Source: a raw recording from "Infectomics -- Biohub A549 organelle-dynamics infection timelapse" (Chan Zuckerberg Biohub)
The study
Live A549 human lung adenocarcinoma cells carrying fluorescent reporters were imaged in 3D over time on Mantis, a correlative label-free and light-sheet microscope, in three conditions: uninfected (well B2), dengue virus at MOI 5 (B3) and Zika virus at MOI 5 (B4), 81 fields each.

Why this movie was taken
It is one field of a systematic collection following cell organization under infection; it was not chosen for what it shows and may be uneventful. Cells received Zika virus at MOI 5; no channel reports which cells are infected. Left: fluorescence, green = CAAX-mScarlet (plasma membrane), magenta = H2B-IFP (nucleus). Right: label-free phase of the same field, one plane. 0.260 µm per pixel; 11 frames, 120 min apart, from 5 h to 25 h after infection (taking the archive's 'hours post perturbation' as the first frame). Fluorescence is a projection that may not span the cells' whole depth, shown with gamma 0.7 and fixed contrast; the brightest parts can saturate. Bleaching, drift and focus are uncorrected. Fields of one well can overlap, so they are not independent replicates.

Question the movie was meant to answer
What, if anything, changes in the cells' membranes, nuclei, shape, number and phase appearance between 5 and 25 h after Zika virus addition?

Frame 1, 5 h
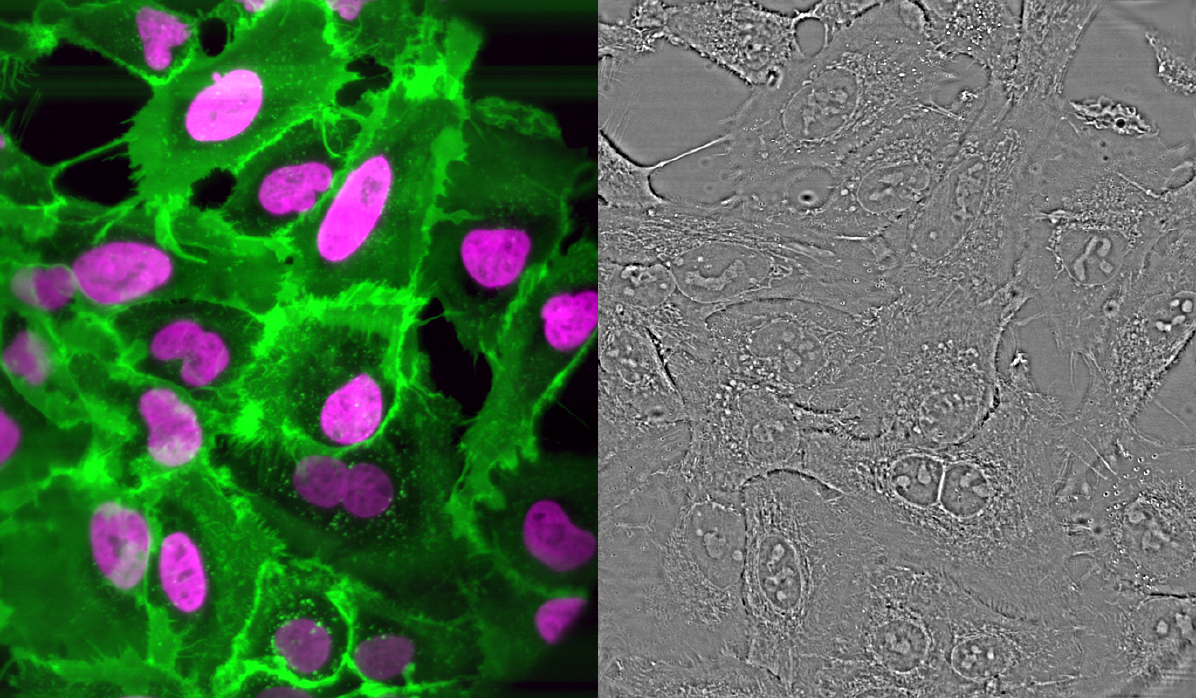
These A549 cells form a nearly continuous epithelial sheet, and the experiment asks how that organization holds up once Zika virus has been added. CAAX-mScarlet is held in the inner leaflet of the plasma membrane by its lipid tail, so it outlines edges, protrusions and some internal vesicles; H2B-IFP marks chromatin, and phase shows nucleoli and granular organelles without a label. In other work, Zika enters by endocytosis, replicates on remodelled ER beside the nucleus and can later cause vacuoles, rounding and death. No channel reports infection here, so any one cell's status is unknown.

At 5 h the cells look healthy and adherent. They are spread flat, with spiky filopodia or retraction fibres at free edges and bright CAAX where membranes ruffle or overlap, leaving a few cell-free gaps. CAAX puncta in the cytoplasm are probably endosomes or other trafficking vesicles. Every clearly visible nucleus appears to be in interphase, with nucleoli in phase and no condensed chromosomes. H2B brightness differs between cells, probably reflecting reporter expression. One nucleus carries a small bleb, several are indented, and two lie pressed together, perhaps in a binucleate cell. Such irregularities are common in this cancer line, and this early they cannot be assigned to the virus.

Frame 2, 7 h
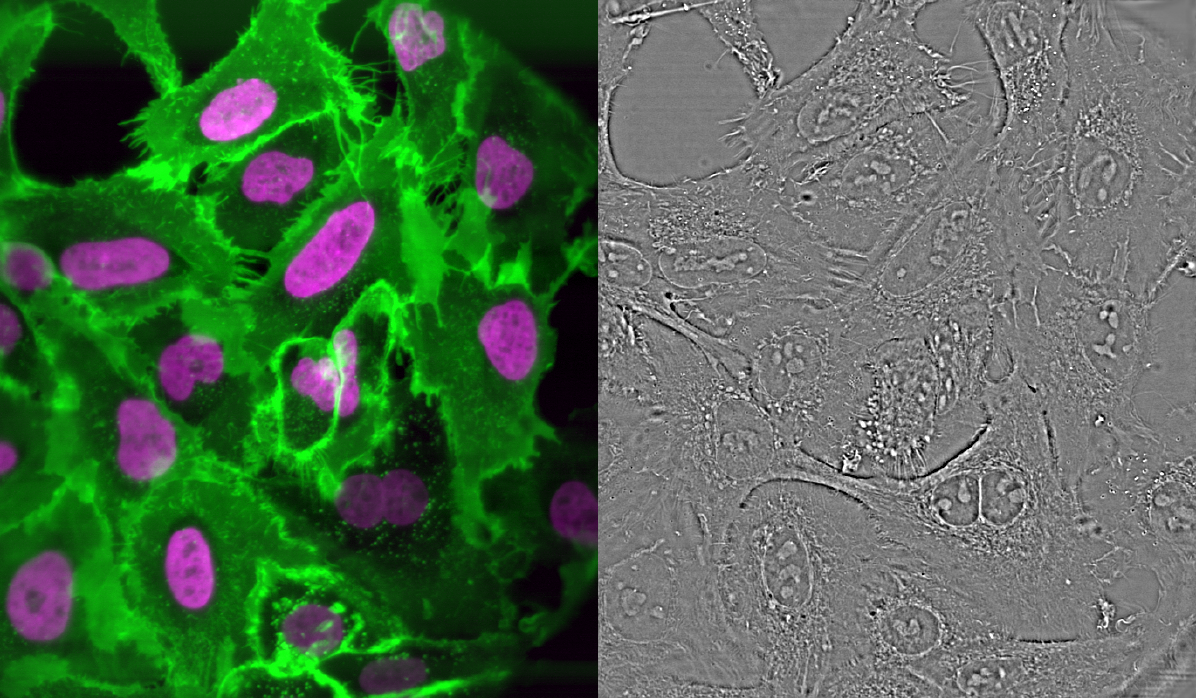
The sheet is still remodelling and probably still proliferating. Near the centre, where one cell held a single smooth nucleus at 5 h, two smaller, lobed nuclei now lie side by side with a bright CAAX-mScarlet boundary running between them. The likeliest reading is that this cell divided between frames: the daughters have reformed nuclei, remain taller than their neighbours with folded, bright membrane, and pack refractile granules around themselves in phase. Mitosis itself was not captured, so a neighbour climbing over, or an early stressed cell, is not excluded.

Other cells crawl. On the right, one cell has moved inward and its spread body now covers most of the gap beside the dividing site, while its neighbour's nucleus shifted away. Filopodia and retraction fibres bridge the cells they leave behind. The paired nuclei travelled together without CAAX between them, which strengthens the binucleate reading. None of this is specific to Zika. The general drop in H2B brightness may be bleaching.

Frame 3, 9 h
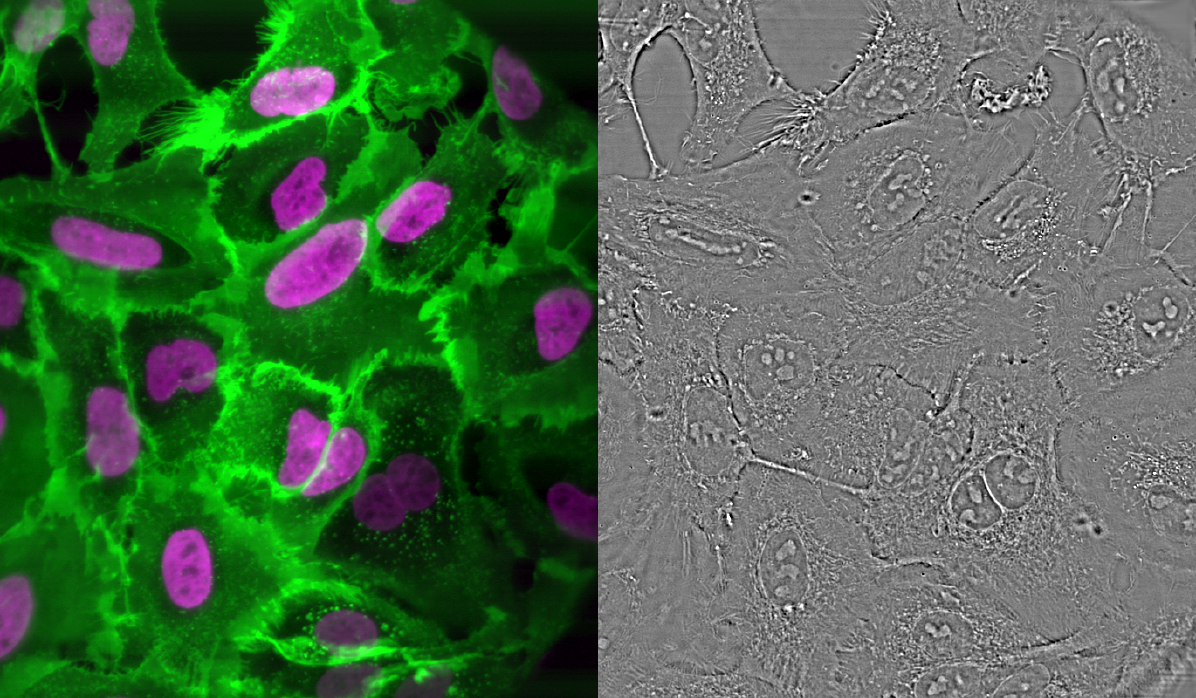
The sheet is spreading and closing its gaps, and the paired cells at the centre now behave like daughters settling after division. Their nuclei have become smoother and larger, together growing from about 270 to 370 µm², with one thin CAAX-mScarlet boundary still between them, while the tall folds and refractile granules have largely gone and the cells have flattened. Recovery like this strengthens the division reading and weakens that of an early stressed cell.

Crawling continues. In the upper left, a nucleated cell has moved into what was a large gap, and a nearby cell shows a dense brush of filopodia or retraction fibres. In the upper right, cells have rearranged enough that matching nuclei is uncertain, including a bright one now beside the long central nucleus.

Among them lies a clump with crumpled CAAX and coarse granules but no visible H2B. A similar nucleus-free clump already lay at the sheet's free edge in this region at 5 h, so this is probably an old cell remnant carried about by moving neighbours rather than a fresh death, and Zika cannot be blamed. The binucleate cell persists, and other nuclei look interphase.

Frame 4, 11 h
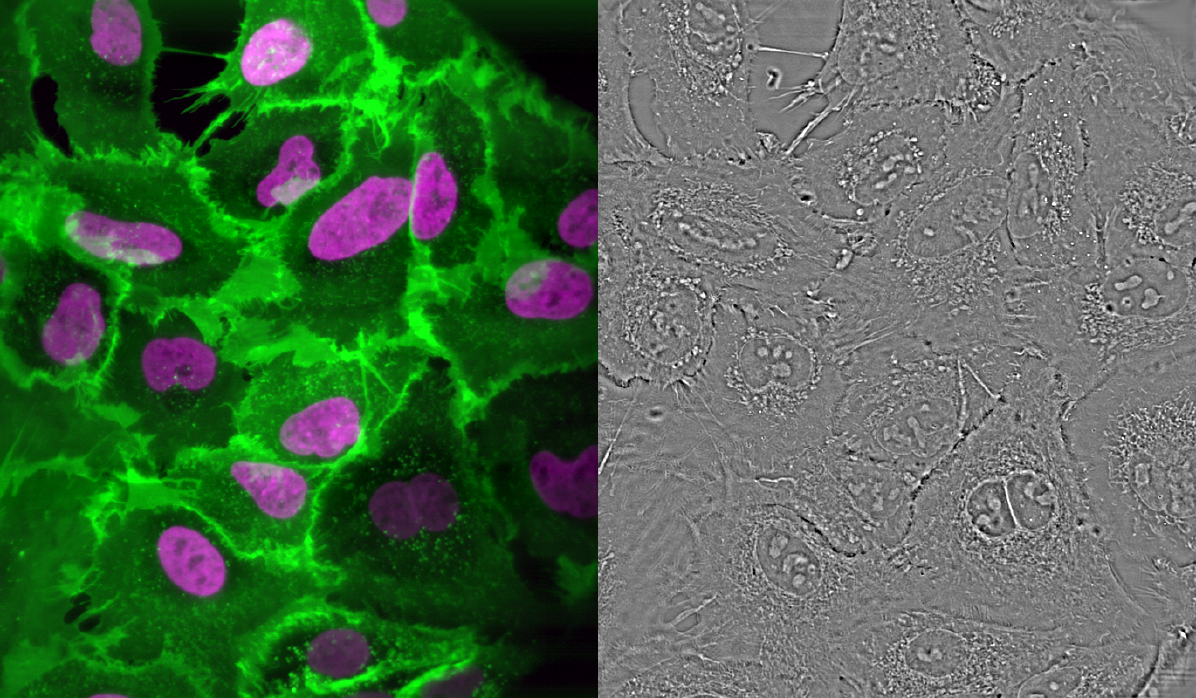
The presumed daughter cells are now parting, each becoming an independent member of the sheet. Their nuclei, pressed together at 9 h, sit well apart at the centre, each smooth-edged, interphase-like, grown to about 215–265 µm² and in its own CAAX-outlined territory. This fits post-mitotic spreading and further weakens the stressed-cell reading.

Neighbours are sliding over or under one another rather than meeting only edge to edge. Bright CAAX-mScarlet patches now overlie parts of several nuclei, probably overlapping lamellae stacked in the projection. The indented nucleus near the top has become more constricted, perhaps squeezed by this crowding. On the left, a cell has probably crawled toward the long nucleus, though a newcomer is possible. The filopodial brush has thinned to fewer, longer fibres. The crumpled clump has dwindled to a small granular patch where upper cells meet, so it was probably loose and has been broken up or cleared.

In the kidney-shaped nucleus's notch, CAAX puncta cluster, probably recycling or Golgi-derived vesicles near the centrosome. The binucleate cell persists; no widespread rounding or vacuolation suggests Zika damage yet.

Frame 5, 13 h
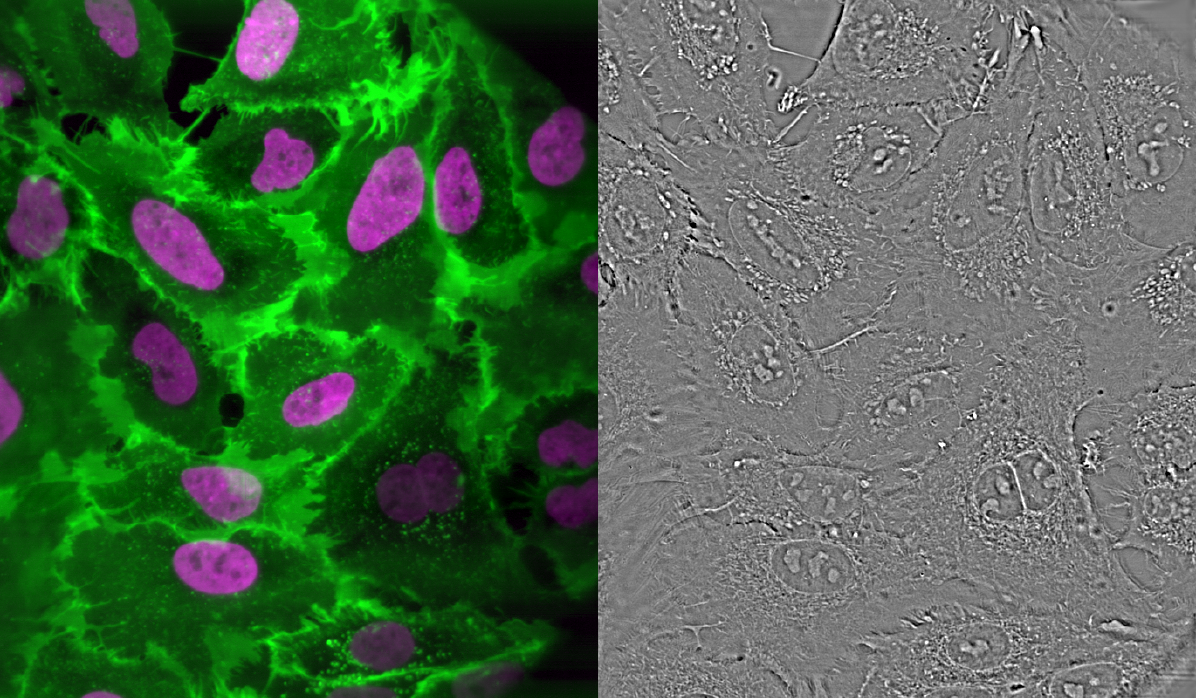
The sheet keeps rearranging by crawling and overlap, and at least one nuclear deformation has eased for now. The constricted nucleus near the top has become broader and more compact, keeping a notch and small lobes, as the CAAX-mScarlet patch over it withdrew. This fits squeezing by a neighbour's lamella better than nuclear breakdown, although rotation could contribute.

The long nucleus on the left has turned and shifted inward, and its overlying patch is gone too. The long central nucleus has swung more upright and parted from its neighbour, so their contact is being reshaped. The lower presumed daughter has moved closer to the cell below, and a new CAAX patch over its nucleus suggests fresh overlap. Beside the kidney-shaped nucleus's cell, a tiny gap has widened into a rounded hole, probably a local loss of contact rather than a vacuole.

At the right edge, two nuclei sit where one irregular nucleus was clear; division, arrival or unmasking all remain possible. The binucleate cell persists, without widespread rounding or vacuolation.

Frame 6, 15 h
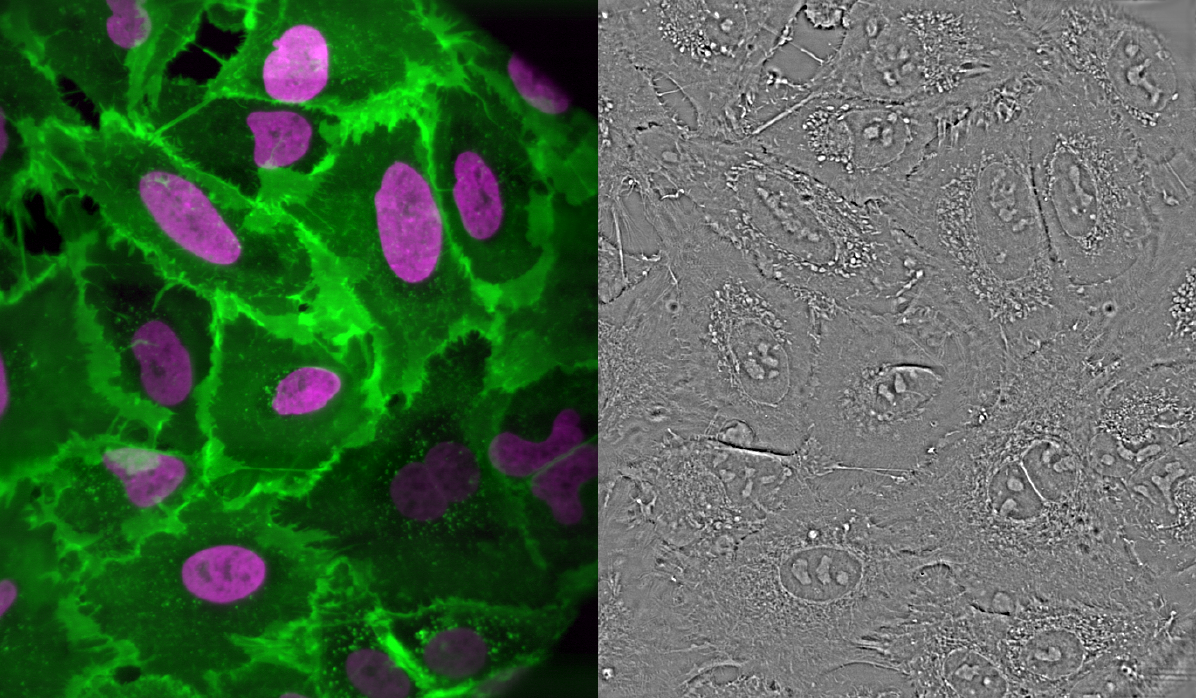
The sheet is still breaking and remaking contacts by crawling. The rounded hole beside the kidney-shaped nucleus has sealed, and a continuous CAAX-mScarlet boundary now runs there, which supports a transient loss of contact rather than a vacuole. Gaps have meanwhile opened at the upper left, crossed by thin fibres, where a nucleated cell stood at 13 h; it has probably crawled toward or beyond the field edge, since no remnant is visible.

The presumed daughters keep separating: the lower one has moved left with a CAAX patch still overlying its nucleus, while the upper one occupies a broader, smoother territory. The formerly constricted nucleus near the top has filled out further, though it remains angular.

At the right edge, the paired nuclei have moved inward and are strongly lobed, with a CAAX line between them. They probably belong to separate cells, but their origin is unresolved. The binucleate cell persists, and widespread rounding or vacuolation remains absent.

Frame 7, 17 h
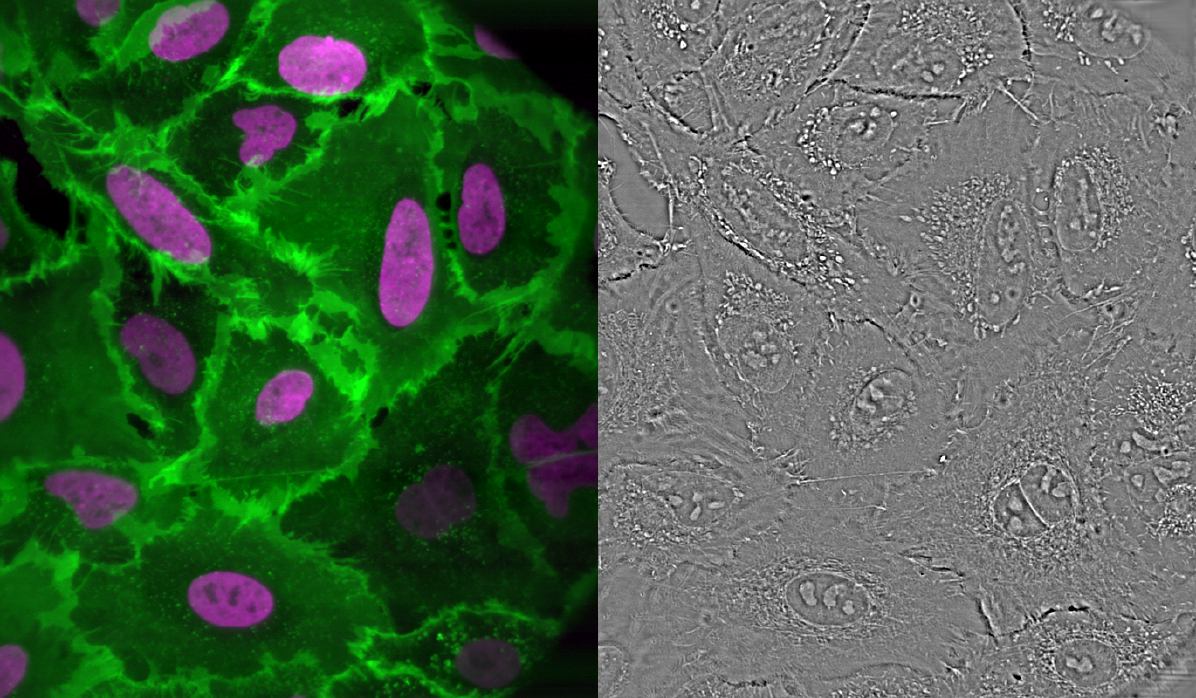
The sheet stays motile, and its nuclei are deforming in both directions as cells spread and pull on each other. The nucleus near the top, which had been filling out, is strongly notched and lobed again, so its shape fluctuates rather than recovering steadily. CAAX-mScarlet overlaps only its lower lobe, so a neighbour's lamella may contribute, but internal cytoskeletal forces could too. The kidney-shaped nucleus has instead become fuller, with a shallower notch.

The cell with the long central nucleus now spreads broadly to one side, its nucleus narrower and off-centre and its phase granules gathered beside it, as in a polarized crawling cell. Small holes crossed by membrane bridges line its border with the neighbour, probably contacts under tension.

A nucleated cell fills the uppermost gap, while the one at the left edge has widened. The lower presumed daughter has lost its overlying patch. The binucleate cell is clearest in phase, its H2B now faint. Zika-like widespread vacuolation or rounding remains absent.

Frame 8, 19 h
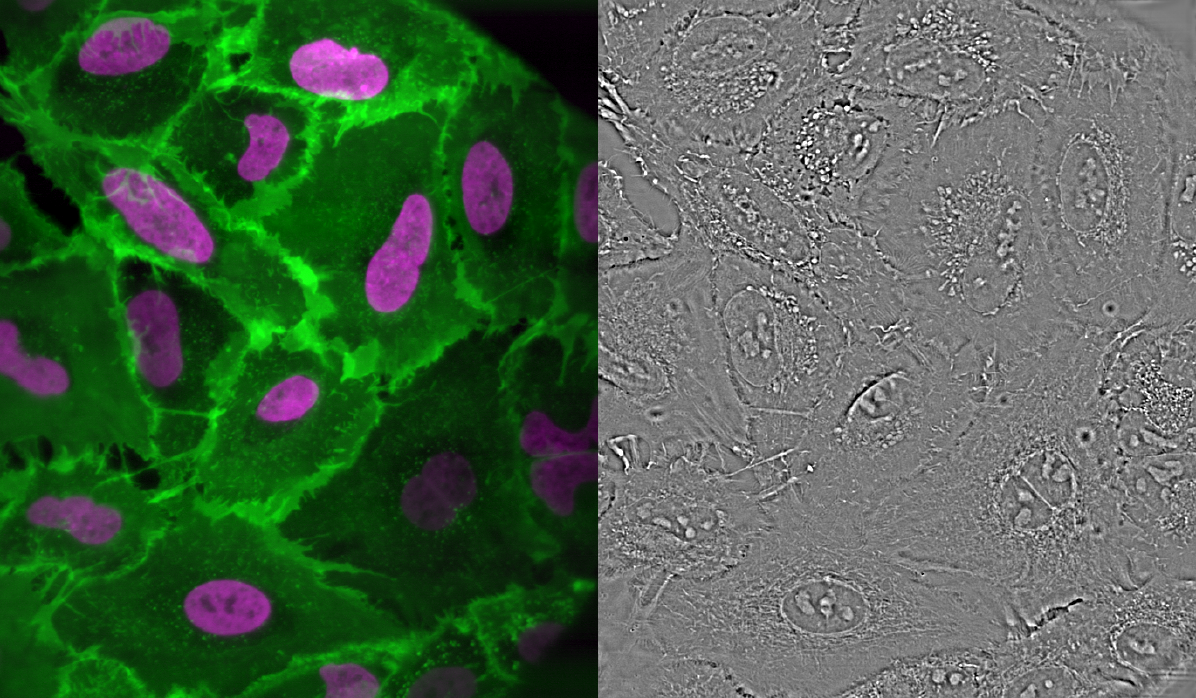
Crawling and tension are still reshaping nuclei, and the direction differs from cell to cell. The long central nucleus, a smooth ellipse at 17 h, has become waisted with little change in its length of about 35 µm, while its chromatin stays evenly textured. It is probably bending or being squeezed by the cytoskeleton rather than entering division or fragmenting. Coarse phase granules remain gathered on one side of it, keeping the cell polarized. The neighbour across its stretched border has a smoother, oval nucleus, and the holes there have mostly shrunk, so that contact is holding for now.

The notched nucleus near the top is now bean-shaped and no CAAX-mScarlet patch overlies it. Refractile granules crowd more densely around it, perhaps because the cell has contracted and become taller; an early stress response is possible. At lower left the lower presumed daughter's nucleus has stretched and become bilobed, and small gaps crossed by CAAX strands have opened above its cell, so it is losing contacts while its sister stays spread with a smooth nucleus.

The left-edge gap has narrowed. Nuclei have appeared at the right and bottom edges, probably by migration. The binucleate cell persists, and Zika-like damage remains undemonstrated.

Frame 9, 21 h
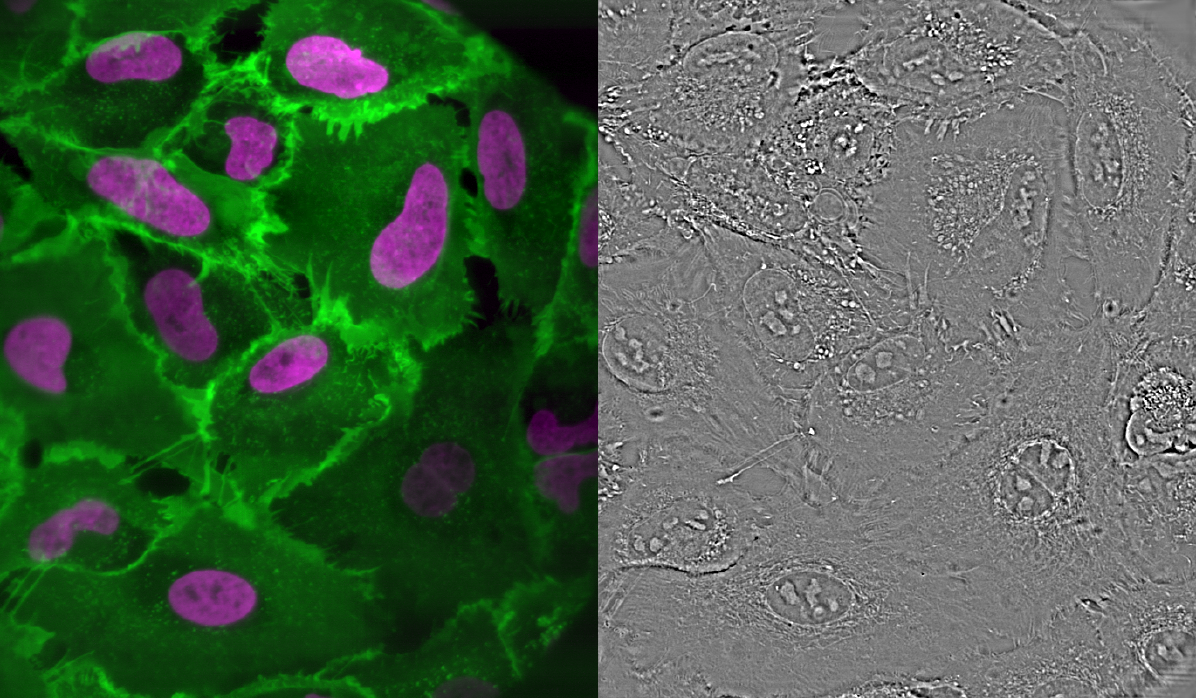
The sheet is shifting from spreading to local retraction in places, and neighbours move into the space that opens. The cell with the long nucleus at upper left has pulled back the broad lamella it extended toward the centre. Its edge left a web of CAAX-mScarlet retraction fibres and a small hole, and the dim kidney-shaped-nucleus cell now reaches further into that area. Adhesions probably held the fibres as the cell body contracted.

The stretched border beside the long central nucleus has opened into a larger gap, and that nucleus now curves around the granules packed on its other side. The left-edge gap has nearly closed, and the constricted nucleus below it is now compact and comma-shaped. The upper presumed daughter's nucleus has enlarged from about 170 to 240 µm² and lost its sharp phase edge, consistent with flattening, while its sister's nucleus bends further.

At the right edge, the upper of the two lobed nuclei is now a crescent around a dense, rounded cluster of refractile granules or vacuoles. Granules already lay beside this nucleus at 17–19 h, so the cluster has compacted or brightened rather than appeared anew. Stress, contraction or an infection-related perinuclear change could explain it, but one cell cannot decide. The binucleate cell persists.

